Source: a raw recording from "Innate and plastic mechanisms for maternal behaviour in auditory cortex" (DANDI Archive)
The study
The authors image calcium in excitatory or inhibitory neurons of the auditory cortex of female mice while playing tones, recorded pup distress calls, and calls morphed in tempo. They ask how much of the cortex's sensitivity to pup calls is innate, and how experience with pups and oxytocin shape it.

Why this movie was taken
It is one of many raw recordings, not chosen for its content. This C57BL/6 virgin female was never co-housed with pups; she is a control for hearing calls under the microscope on three consecutive days, here day 2. Calls played were j5b and j6b (prototypical: the most common interval between syllables) and j1a (non-prototypical); sound times are not stored. One grey panel shows two-photon imaging in vivo of a calcium indicator (name not recorded) in excitatory neurons; a cell brightens as calcium rises with firing. The clip covers 58.62 s, 0.256 s per frame, from the middle of a recording of about 5 min. Each frame averages 5 raw frames (1.3 s), with slight smoothing, so brief events are blurred; flickering grain is photon noise. Motion and bleaching are uncorrected; contrast is fixed; scale and orientation are unknown.

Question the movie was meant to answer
In a pup-naive female, do auditory cortex excitatory neurons change their activity while prototypical and non-prototypical pup calls are played, and which cells?

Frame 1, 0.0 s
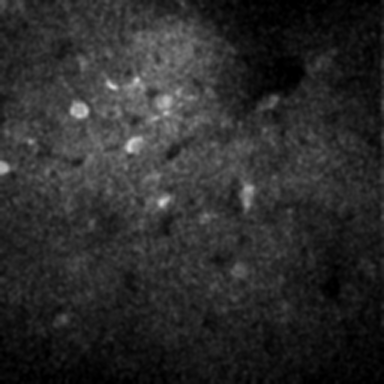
Excitatory neurons of the auditory cortex are seen here in a living, pup-naive female, sparse somata set in a felt of dendrites and axons. Sound reaches them through the thalamus and through neighbouring cortical cells, while local inhibitory neurons, not labelled here, limit their firing. When an excitatory neuron spikes, voltage-gated channels admit calcium, the indicator binds it and the soma brightens; in cortex generally, these transients rise quickly and decay over about a second or so. The experiment asks whether calls at the typical pup tempo, or an atypical one, recruit particular cells without any experience of pups.

At this moment about ten somata stand out from a dim, diffuse neuropil glow. Some are crescents or partial rings, as expected when the indicator fills the cytoplasm but not the nucleus; the rounder, more evenly filled soma nearby may carry indicator in its nucleus too, often a sign of heavy expression. A single frame cannot separate firing from high resting fluorescence, so these bright cells are not yet "active" cells. Most neurons are probably near rest and hidden in the neuropil. Dark, unlabelled gaps are probably blood vessels, and the large dim area beside the brightest neuropil may lie in the shadow of a surface vessel.

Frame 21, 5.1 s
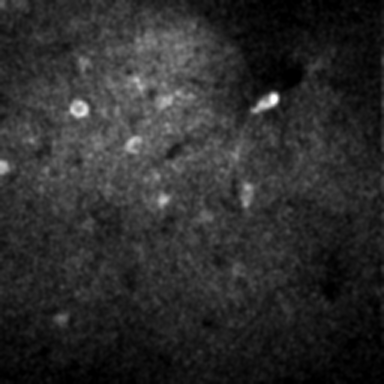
Three well-separated excitatory neurons brighten together in the first second: the soma beside the dark, probably vascular gap, the ring-shaped soma, and a small soma far from both. All three rise at about 0.5–0.8 s, peak by about 1.5 s and fade towards 4 s, so they probably each fired a short burst. The vessel-side soma then climbs steeply from about 4.6 s to become the brightest cell at 5.1 s, its tapering process, probably a proximal dendrite, lit with it. This second, larger rise suggests more spikes, whose calcium adds up faster than pumps and buffers can clear it. The ring-shaped soma is also rising again by 5.1 s.

Most neighbours, including the crescent soma, hold their starting level, so this is not a field-wide brightness change. Activity confined to few cells fits awake rat auditory cortex, where a sound strongly drives fewer than about 5% of neurons at any instant (PMC2214813). The near-simultaneous first rises could mean shared input, but without sound times that input could be a call or spontaneous network activity. The thin arc that faded within about a second was probably a neurite ending a brief transient. The round soma now shows a clear ring, so its nucleus largely excludes the indicator, weakening my earlier suggestion of nuclear filling.

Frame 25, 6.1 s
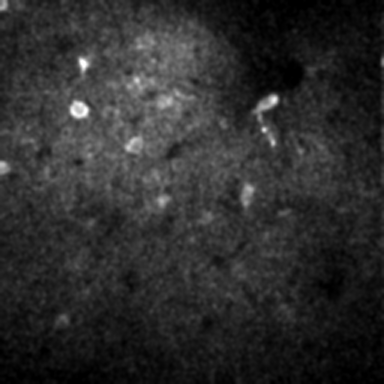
A small tapered excitatory neuron near the ring-shaped cell has probably just fired a burst. Its soma is dim until about 5.1 s, is halfway up by 5.6 s and is among the brightest cells at 6.1 s. The ring-shaped neuron, already rising at 5.1 s, reaches its own peak near 5.9 s, while the first neuron beside the probable vessel passes its peak at about 5.4 s and starts to dim as calcium is pumped out and buffered. The three rises are about half a second apart, so they overlap without being simultaneous. A chain of excitation, a common input with different latencies, or chance could all produce this order.

A thin, beaded process also emerges near the base of the first neuron, faint at 5.6 s and distinct by 6.1 s. Calcium entry is the most likely cause, since the crescent soma and other resting cells keep their brightness and outline. It could be that cell's dendrite, another cell's neurite or a passing axon with its beads as varicosities. Frame averaging stretches an abrupt change to about a second, so the gradual appearance does not show a signal spreading slowly from the soma.

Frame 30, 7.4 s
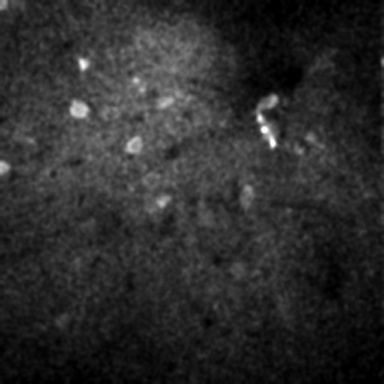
The beaded process carries a large calcium rise while the neurons that fired before it recover. It climbs from 6.1 s to a peak near 7.2 s, where it outshines everything else, and two small profiles beyond its tip brighten and peak with it. They lie along its continuation, so they are probably further parts of the same neurite filling with calcium during the same event. Resting somata such as the crescent cell keep their brightness and shape, which argues against the tissue simply moving to another depth.

The soma of the first neuron meanwhile dims to about half its peak, and the ring-shaped and small tapered somata begin to fade too, as expected if pumps and buffers are clearing their calcium. The oval soma drifts slightly lower. The process looks continuous with the first neuron, but it rises almost two seconds after that soma did and did not follow its bout at 1 s. It may therefore belong to another cell that overlaps it, although a delayed dendritic event remains possible.

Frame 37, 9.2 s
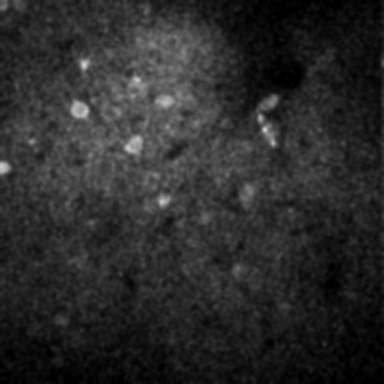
No new burst starts in this interval; the cells and the beaded process that were active clear their calcium. The beaded process has passed its peak and falls to roughly half by 9.2 s with its beads in place, and the two small profiles beyond it fade with it. That parallel time course supports their being parts of one neurite rather than separate structures.

The small tapered soma dims steadily and is close to halfway down at 9.2 s, and the ring-shaped soma also declines from its earlier peak. Each takes about two to three seconds to lose half its rise. Several spikes close together, a slow indicator or a large calcium load could all give such slow recovery. The soma beside the probable vessel has levelled off, slightly above where it began.

As the process dims, a broader, faint body shows alongside the beads, perhaps a thicker dendrite or a second cell, so my assignment of the process to the first neuron is less certain. The crescent soma and other resting cells do not change, so the fading is best read as falling calcium.

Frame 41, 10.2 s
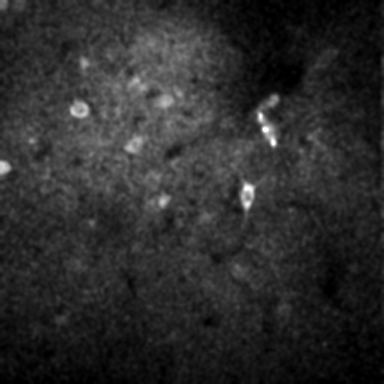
The oval excitatory neuron beside the probable capillary has probably just begun a burst. Its soma is dim until about 9.7 s, lifts slightly by 10.0 s, then jumps to among the brightest cells at 10.2 s. The indicator fills a ring of cytoplasm around a dark nucleus and lights fine processes at both poles, probably proximal dendrites, as expected if calcium enters soma and dendrites together.

The beaded process rises again at nearly the same moment, starting at about 9.7 s and halfway up by 10.0 s, and the ring-shaped soma turns upward at 10.2 s. The adjoining vessel-side soma hardly changes, so this second event in the process occurs without a matching somatic burst there and weakens the idea that it is that cell's dendrite. Resting somata stay as they were, and the small tapered soma goes on fading, so a change of depth would not explain this.

Three structures turning up within about half a second suggest shared input, though neighbouring cells can coincide by chance. Without sound times, none can be tied to a call.

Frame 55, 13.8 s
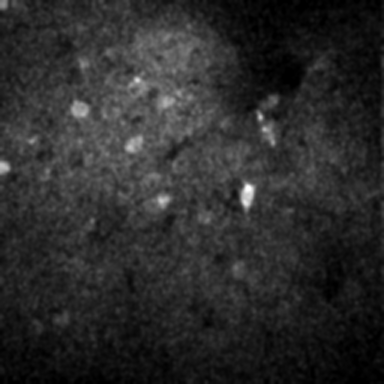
The oval excitatory neuron completes its rise and then clears calcium, together with two other active structures. Its soma brightens until about 11.3 s, hiding the dark nucleus at the display limit, then dims while remaining the brightest cell at 13.8 s. Frame averaging alone spreads an abrupt rise over about 1.3 s, so a short volley of spikes at the onset could account for most of this climb. Its fine dendrites are lit at 10.8 s and largely lost by 12.0 s, as expected if thin processes with little volume clear calcium faster than the soma.

The beaded process peaks at about 10.8 s and the ring-shaped neuron at about 11.3 s, so all three reach their maxima within half a second before fading. The ring-shaped cell loses half its rise in about 1.5 s, whereas the oval cell needs about three, which suggests a smaller load or fewer late spikes in the ring cell. This overlap strengthens the hint of shared input to cells lying well apart. Most other somata change little, so the event recruits few visible neurons.

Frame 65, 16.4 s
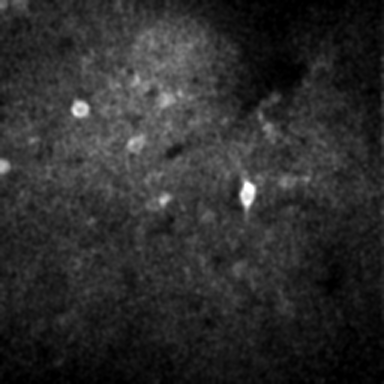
The oval excitatory neuron clears calcium and then fires again, probably in a second burst. Its soma dims steadily from 13.8 to about 15.1 s, holds near that level until 15.9 s, then jumps to the brightest in the field by 16.4 s, with processes at both poles lit again. New calcium entry outpacing clearance best explains so abrupt a rise.

The ring-shaped neuron also fades until about 15.4 s and is halfway up again by about 16.1 s, slightly ahead of the oval cell, its nucleus still dark. This is the second time the two cells have risen almost together, strengthening the hint of shared input, whether sound or spontaneous network activity; two coincidences cannot establish a link.

A small body with a thin process beside the oval cell starts to brighten at about 15.4 s, roughly half a second before the soma's main jump. It may be a dendrite of that cell already receiving input, or a neurite of a neighbour. The crescent soma does not change, so these rises are not refocusing. The beaded process stays dim this time.

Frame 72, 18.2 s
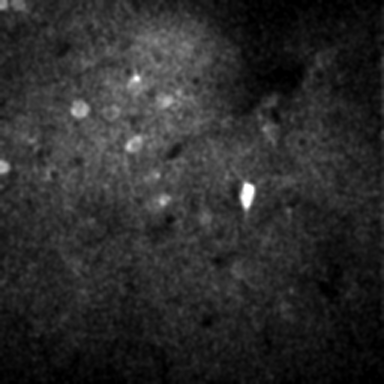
The oval excitatory neuron reaches the top of its second burst and begins to clear it. Its soma brightens to a peak near 17.2 s, hiding the nucleus, and faint branches around it, probably its dendrites, are lit at 16.6–16.9 s and largely fade by about 17.7 s. The area of soma at the display limit then shrinks, so calcium is already falling by 18.2 s although the cell is still very bright. Dendrites dimming before the soma fits faster clearance in thin processes.

The ring-shaped neuron peaks at 16.6 s and dims from then on, losing most of its rise by 18.2 s. It probably fired less and cleared a smaller load. The two cells therefore share an onset more clearly than a time course. The small body beside the oval cell fades over the same second, much like the oval cell's dendrites.

At 18.2 s a compact spot beside the brightest neuropil brightens abruptly within a faint body, perhaps the start of another neuron's event.

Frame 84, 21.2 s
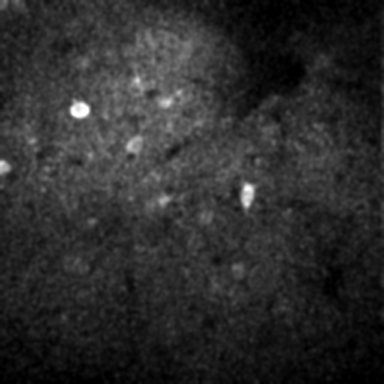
The ring-shaped excitatory neuron now fires its strongest burst so far while the oval cell clears calcium. Its soma is still modest at 18.7 s, brightens abruptly with a dark nucleus at 19.2 s, is brightest at about 20.0–20.2 s and eases slightly by 21.2 s. Several spikes adding calcium are the likely cause. The dark nucleus is lost because the whole soma reaches the display limit.

The oval neuron dims until about 20.2 s, then levels off or rises slightly, perhaps held up by a few further spikes. Because the ring cell rises without a matching jump here, my suggestion of shared input to the pair is weaker.

The compact spot beside the brightest neuropil holds until 19.2 s, then drops by 19.7 s. Allowing for frame averaging, it lasted only a fraction of a second, far less than the somatic transients here, so it was a very brief local signal or a momentary movement rather than a clear somatic burst. A soma nearby rises modestly from about 19.5 s, peaks near 20.2 s and is nearly back by 21 s, probably a small, brief firing event overlapping the ring cell's.

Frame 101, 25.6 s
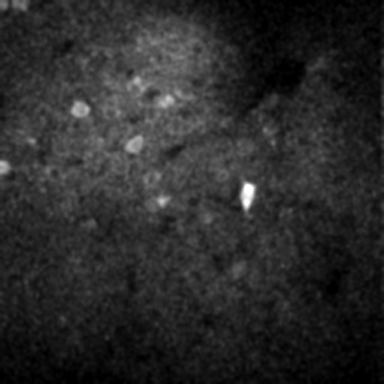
The oval excitatory neuron fires a third burst while the ring-shaped neuron clears its calcium. The oval soma fades to its lowest point of this interval at about 23 s, brightens by 23.6 s and reaches its peak at about 24.3–24.6 s, much of it at the display limit, with the tapering process at its base lit. It has begun to dim but is still very bright at 25.6 s, as expected for slow clearance of a large load, perhaps with further spikes.

The ring-shaped neuron stays near the limit until about 22.8 s, with a slight second lift around 22.3 s that may mark a few late spikes. It then declines steadily to a modest level, its nucleus visible again at 24.1 s. Its fall continues straight through the oval cell's rise, which further weakens the idea of shared input and also argues against a field-wide brightness change. A faint soma beyond the oval cell lifts slightly at the oval cell's onset, too weakly to interpret alone.

The oval cell's three onsets lie roughly 6–7 s apart. That spacing could reflect repeated sound or spontaneous bursting; without sound times, they cannot be separated.

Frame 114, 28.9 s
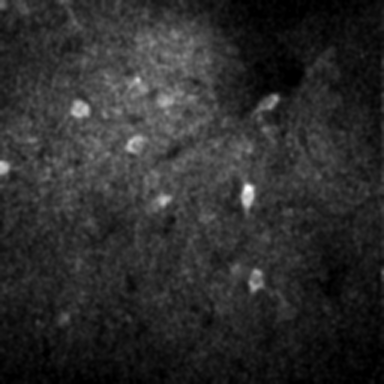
Several excitatory neurons fire small or new events as the oval cell clears its third burst. A small distant soma rises from 26.1 to about 27.1 s, then fades, and the ring-shaped neuron makes a small rise over the same second. The two probably fired a few spikes each almost together.

The oval soma falls only gradually after 25.6 s and is still the brightest at 28.9 s, as expected if pumps and buffers are working through a large load, perhaps topped up by a few further spikes.

A soma not distinct before emerges by 28.4 s beyond the oval cell, with a dark nucleus and a faint trailing process, and keeps brightening through 28.9 s. The soma beside the vascular gap, probably the first neuron that fired, is faint at 28.4 s and distinct at 28.9 s, its tapering process lit. Resting somata, including a dim one touching the newcomer, do not change, so calcium entry is the best explanation for both. Their onsets are about half a second apart, which could reflect shared input or chance overlap in a network with frequent events.

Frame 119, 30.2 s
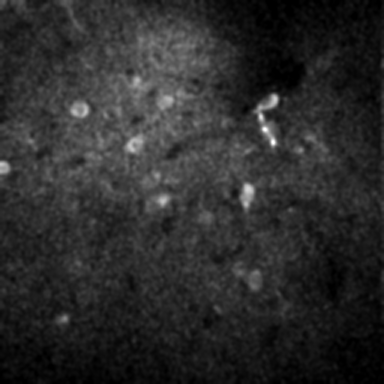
The neuron beside the vascular gap probably fires again. Its soma and tapering process brighten from 28.9 s to a peak at about 29.7 s and are still high at 30.2 s, as expected if calcium entry briefly outpaces clearance. The oval cell keeps dimming throughout, so this is not a field-wide gain.

The beaded process follows, faint at 29.7 s and the brightest structure by 30.2 s. The two small profiles beyond it, last prominent around 7–8 s, rise with it, which fits calcium entering one continuous neurite and its further branches. Its beads brighten in place along their whole length. It also followed this soma's earlier event, which is compatible with it being that cell's dendrite, but the delay is over a second each time and it rose near 10 s without this soma. A second cell, sometimes recruited after the first, is at least as likely.

The newcomer beyond the oval cell peaks near 29.2 s and then fades with its outline in place, a transient followed by clearance. Its overlap with the vessel-side neuron keeps shared input possible.

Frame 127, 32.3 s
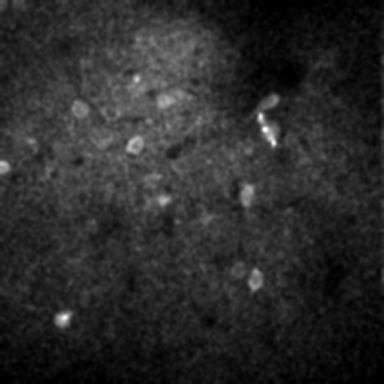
A small, distant excitatory neuron, probably the one that rose weakly near 27 s, probably fires a stronger burst. Its soma is modest at 30.5 s, is climbing by 31.0 s, peaks near 32.0 s and is still among the brightest cells at 32.3 s, with a faint fine process nearby around 31.2–31.5 s. Calcium entry outpacing clearance is the likely cause.

The neuron beside the vascular gap dims steadily while the beaded process holds near its peak until about 31.2 s, then fades with its beads in place and the small profiles beyond it. These different time courses favour separate calcium events in soma and process. The broader body beside the beads also looks brighter; it may be part of the same cell, although light from the beads could add to it. The ring-shaped soma and the oval cell keep dimming, probably through calcium clearance.

The newcomer beyond the oval cell turns upward again at about 32.0 s, its rim brightening around a dark nucleus, which looks like the start of a second burst. It follows the small distant cell by about a second, so activity is passing between different cells rather than rising together.

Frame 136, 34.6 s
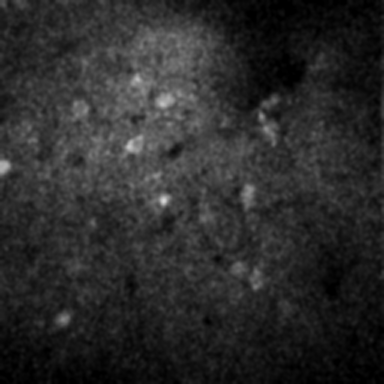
The newcomer beyond the oval cell completes a second burst, larger than its first, while the small distant neuron clears calcium. Its soma brightens to a peak at about 33.0 s with its rim crisp, then falls to a faint profile by 34.6 s. A dim soma touching it keeps nearly the same brightness throughout and only looks clearer as its neighbour fades, so the change belongs to one cell and is best read as a calcium transient. Two bursts about four seconds apart show that this cell can be re-excited soon after recovering.

The small, distant soma fades steadily from 32.3 s to a modest level by 34.6 s, with no second rise. The beaded process also fades with its beads in place, and the neuron beside the vascular gap sinks towards the neuropil. The oval cell continues its slow decline. All fit pumps and buffers restoring calcium in cells that fired over the previous seconds.

The crescent soma and the compact soma between it and the oval cell vary only within noise. No other visible soma starts to fire.

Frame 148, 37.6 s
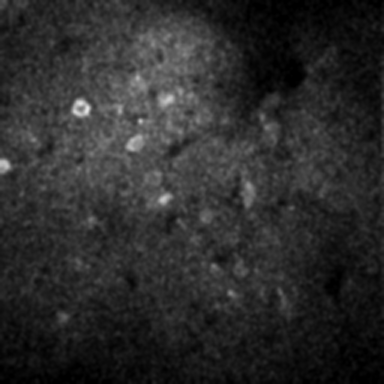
The ring-shaped excitatory neuron probably fires a new burst after about eight seconds of decline and quiet. Its soma stays dim until 37.1 s, then jumps to the brightest in the field by 37.6 s, with cytoplasm surrounding a dark nucleus. The nucleus was already faintly visible from about 36.1 s without any gain in brightness, so calcium entry best explains the jump. No other soma shows a comparable rise, so the firing looks sparse.

The oval cell stays dim. Its earlier 6–7 s spacing has not continued since the third burst, which weakens the idea of a regular rhythm or a reliably repeated sound response. The small distant soma and the newcomer beyond the oval cell keep fading, consistent with calcium clearance; the newcomer is hardly visible by about 36.6 s.

The whole field slips slightly sideways from about 35.5 s, most strongly near 36.4 s, so the mouse may have moved. A small change in depth could accompany it, and the fine processes that appear then, including a point beside the crescent soma that peaks near 37.1 s, could be neurites briefly active or briefly in view.

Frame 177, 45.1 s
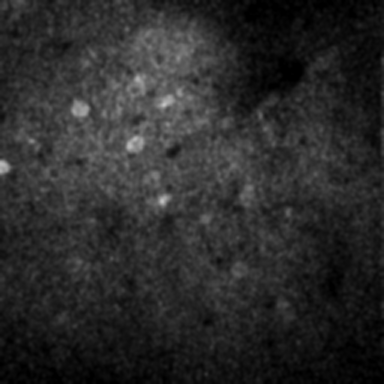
The ring-shaped excitatory neuron carries its new burst to a high calcium load, then clears it. Its soma reaches the display limit by about 38.4–38.9 s, stays near it until about 41.5 s, then falls to modest brightness by 43.8 s and keeps fading through 45.1 s. Continued spiking probably sustains the early phase, until pumps and buffers outpace calcium entry; the limit hides the true peak. The course resembles this cell's burst near 19 s, which also held near the limit for roughly three seconds before a similar decline. The same cell can therefore repeat a large event, but two bursts about 18 s apart cannot show that calls drive it.

The burst outlasts the sideways slip of the field, which has largely reversed by about 39 s, so movement does not account for it.

No other bright soma follows the burst. The oval cell and the neuron beside the vascular gap stay dim. Two faint somata far beyond the oval cell, one of them tailed, lift slightly around 40–41 s, which may be weak activity. Firing thus remains sparse, with no clear sign that this cell's burst recruits visible neighbours.

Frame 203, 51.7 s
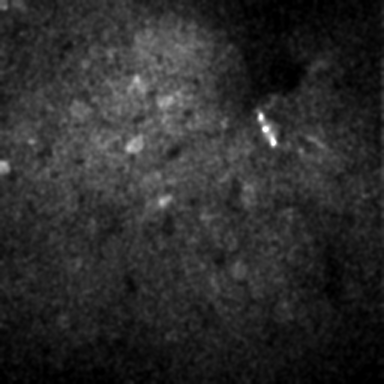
The beaded process near the vascular gap becomes the brightest structure again, through a calcium rise in two steps. It is faint at 47.4 s, makes a small rise by 48.4 s that holds at a low level to 50.7 s, then jumps close to the display limit by 51.7 s. Weak activity followed by a stronger volley would give this course, whether the signal is a local dendritic event or spikes in an axon. The small profiles beyond it brighten with it, as before, and resting somata such as the crescent cell keep their shape, so one neurite filling with calcium explains the change well. The adjoining soma stays dim, giving no support for a burst in that cell driving it and making a separate parent cell more likely.

The ring-shaped neuron shows a brief bright spot at its edge near 48.4 s, timed with the process's first step. It could be a small dendrite or a neurite touching the soma, active for a moment. The soma then fades into the neuropil as its calcium clears. The oval cell stays quiet, and no visible soma clearly fires.

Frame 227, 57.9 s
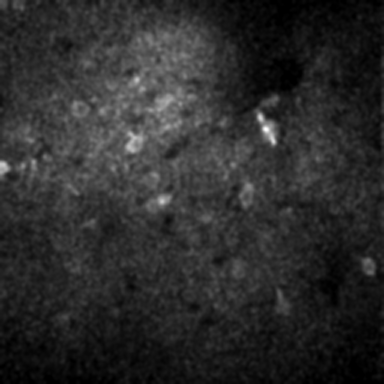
The neuron beside the vascular gap probably fires a modest event: its soma is faint at 52.7 s, becomes a clear ring by 53.8 s with its tapering process lit, peaks near 54.3 s, then fades as calcium clears. The beaded process does not share this course. It stays near the display limit to about 53.5 s, dims while the soma is still bright, and rises again to a second peak at 56.8 s with its beads in place. This weakens the idea that one cell's spikes drive both and points to separate calcium events, probably in different cells.

From about 56.8 s several previously faint structures brighten together and stay raised at 57.9 s: a ring-shaped soma and a tailed one far beyond the oval cell, fine processes near the brightest neuropil, and a short branch at the edge of the crescent soma. Other resting somata keep their outline and nothing dims in exchange, so a burst of shared activity is more likely than a new optical section, though a small movement cannot be excluded. The oval cell stays far below its burst brightness.

Across the clip, clear bursts remain confined to a few neurons; without sound times, none can be assigned to prototypical or non-prototypical calls.

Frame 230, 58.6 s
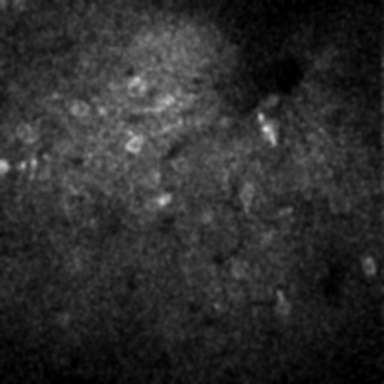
The shared activity that began about a second earlier persists in these last 0.7 s, and no bright soma starts a strong burst. The ring-shaped soma far beyond the oval cell holds its raised brightness, the tailed soma near it is still lit, and fine processes near the brightest neuropil, probably dendrites, remain traceable. A row of small points trailing from a soma at the edge of the field stays bright, perhaps beads on a neurite. The crescent soma keeps a short branch lit at its edge. These structures are far apart yet became visible together, which suggests common input, whether a sound, arousal or spontaneous network activity; a slight movement of the tissue could contribute.

The beaded process dims modestly with its beads in place as its calcium clears, and the oval and vessel-side neurons stay low.

The clip therefore ends with weak activity spread across several faint structures, after strong calcium events in a few cells. That shows sparse activity in this pup-naive cortex, but whether calls drove it needs the missing sound times.

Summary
Auditory cortex excitatory neurons receive sound-related input through the thalamus and neighbouring cortical cells, while inhibition limits their firing. Spikes admit calcium, which brightens the indicator; pumps and buffers then clear it. Here a few neurons fire strong bursts while most visible somata change little.

The neuron beside the probable vessel brightens at about 0.5 s and peaks near 5.4 s, then fires again near 29 s and, modestly, near 54 s. The ring-shaped neuron rises near 1, 5.9, 11 and 16.4 s, with larger bursts from 19.2 and 37.6 s, each holding near the display limit for about three seconds. The oval neuron has the clearest series, jumping at 10.2, 16.4 and about 23.6 s; it then dims and stays quiet. A small tapered soma fires once, at 5.6 s. A small distant soma fires near 1 and 27 s and more strongly at 31 s, and a soma beyond the oval cell fires at 28.4 and 32.3 s. The beaded process has its own large calcium events near 6.4, 10, 30, 51.5 and 56 s.

Resting somata keep their brightness and outline, so these changes are calcium rather than refocusing. The exception is a slight sideways slip of the field around 35–38 s. In the last two seconds several faint somata and processes brighten together.

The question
The movie answers it partly. Some excitatory neurons do change activity in this pup-naive female. The oval cell is the strongest case: dim at 0.0 s, bright around a dark nucleus at 10.2 s, still very bright at 25.6 s, and dim again at 34.6 and 58.6 s. The ring-shaped cell's bursts at 19.2–22.8 and 37.6–41.5 s are equally convincing. The vessel-side, tapered, small distant and newcomer cells also fire, with smaller events.

Whether calls caused these events is not answered at all. Without sound times, prototypical, non-prototypical and spontaneous activity cannot be separated. Cells without a visible burst cannot be called unresponsive, because weak or brief responses may be lost in the averaging and grain.

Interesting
1. The oval neuron fires three times, 6–8 s apart, then stops. This could reflect repeated sound followed by adaptation, or a spontaneous excitable period. I am confident of the bursts but not the cause; three events cannot establish a rhythm. Aligning the full recording to sound times and comparing silent periods would test it.

2. The beaded process near the vessel brightens close to the display limit at 51.7 s while the adjoining soma stays dim, and small profiles beyond it brighten with it each time. In another recording of this field the same day, process and soma again have events without each other. It is probably a neurite of a second cell. I am fairly confident of the independence, less so of the parent. A structural stack would trace it.

3. Cells far apart sometimes rise within half a second of each other, as near 0.5, 10, 16 and 26.5 s. Common input from a call, arousal or spontaneous network activity could do this; correlated spontaneous activity is known in awake mouse auditory cortex (PMC6968873). Confidence is low, because so many events in one minute will coincide by chance: the near-coincidences here do not clearly exceed that expectation. Sound times, pupil tracking and the full recording would test it.

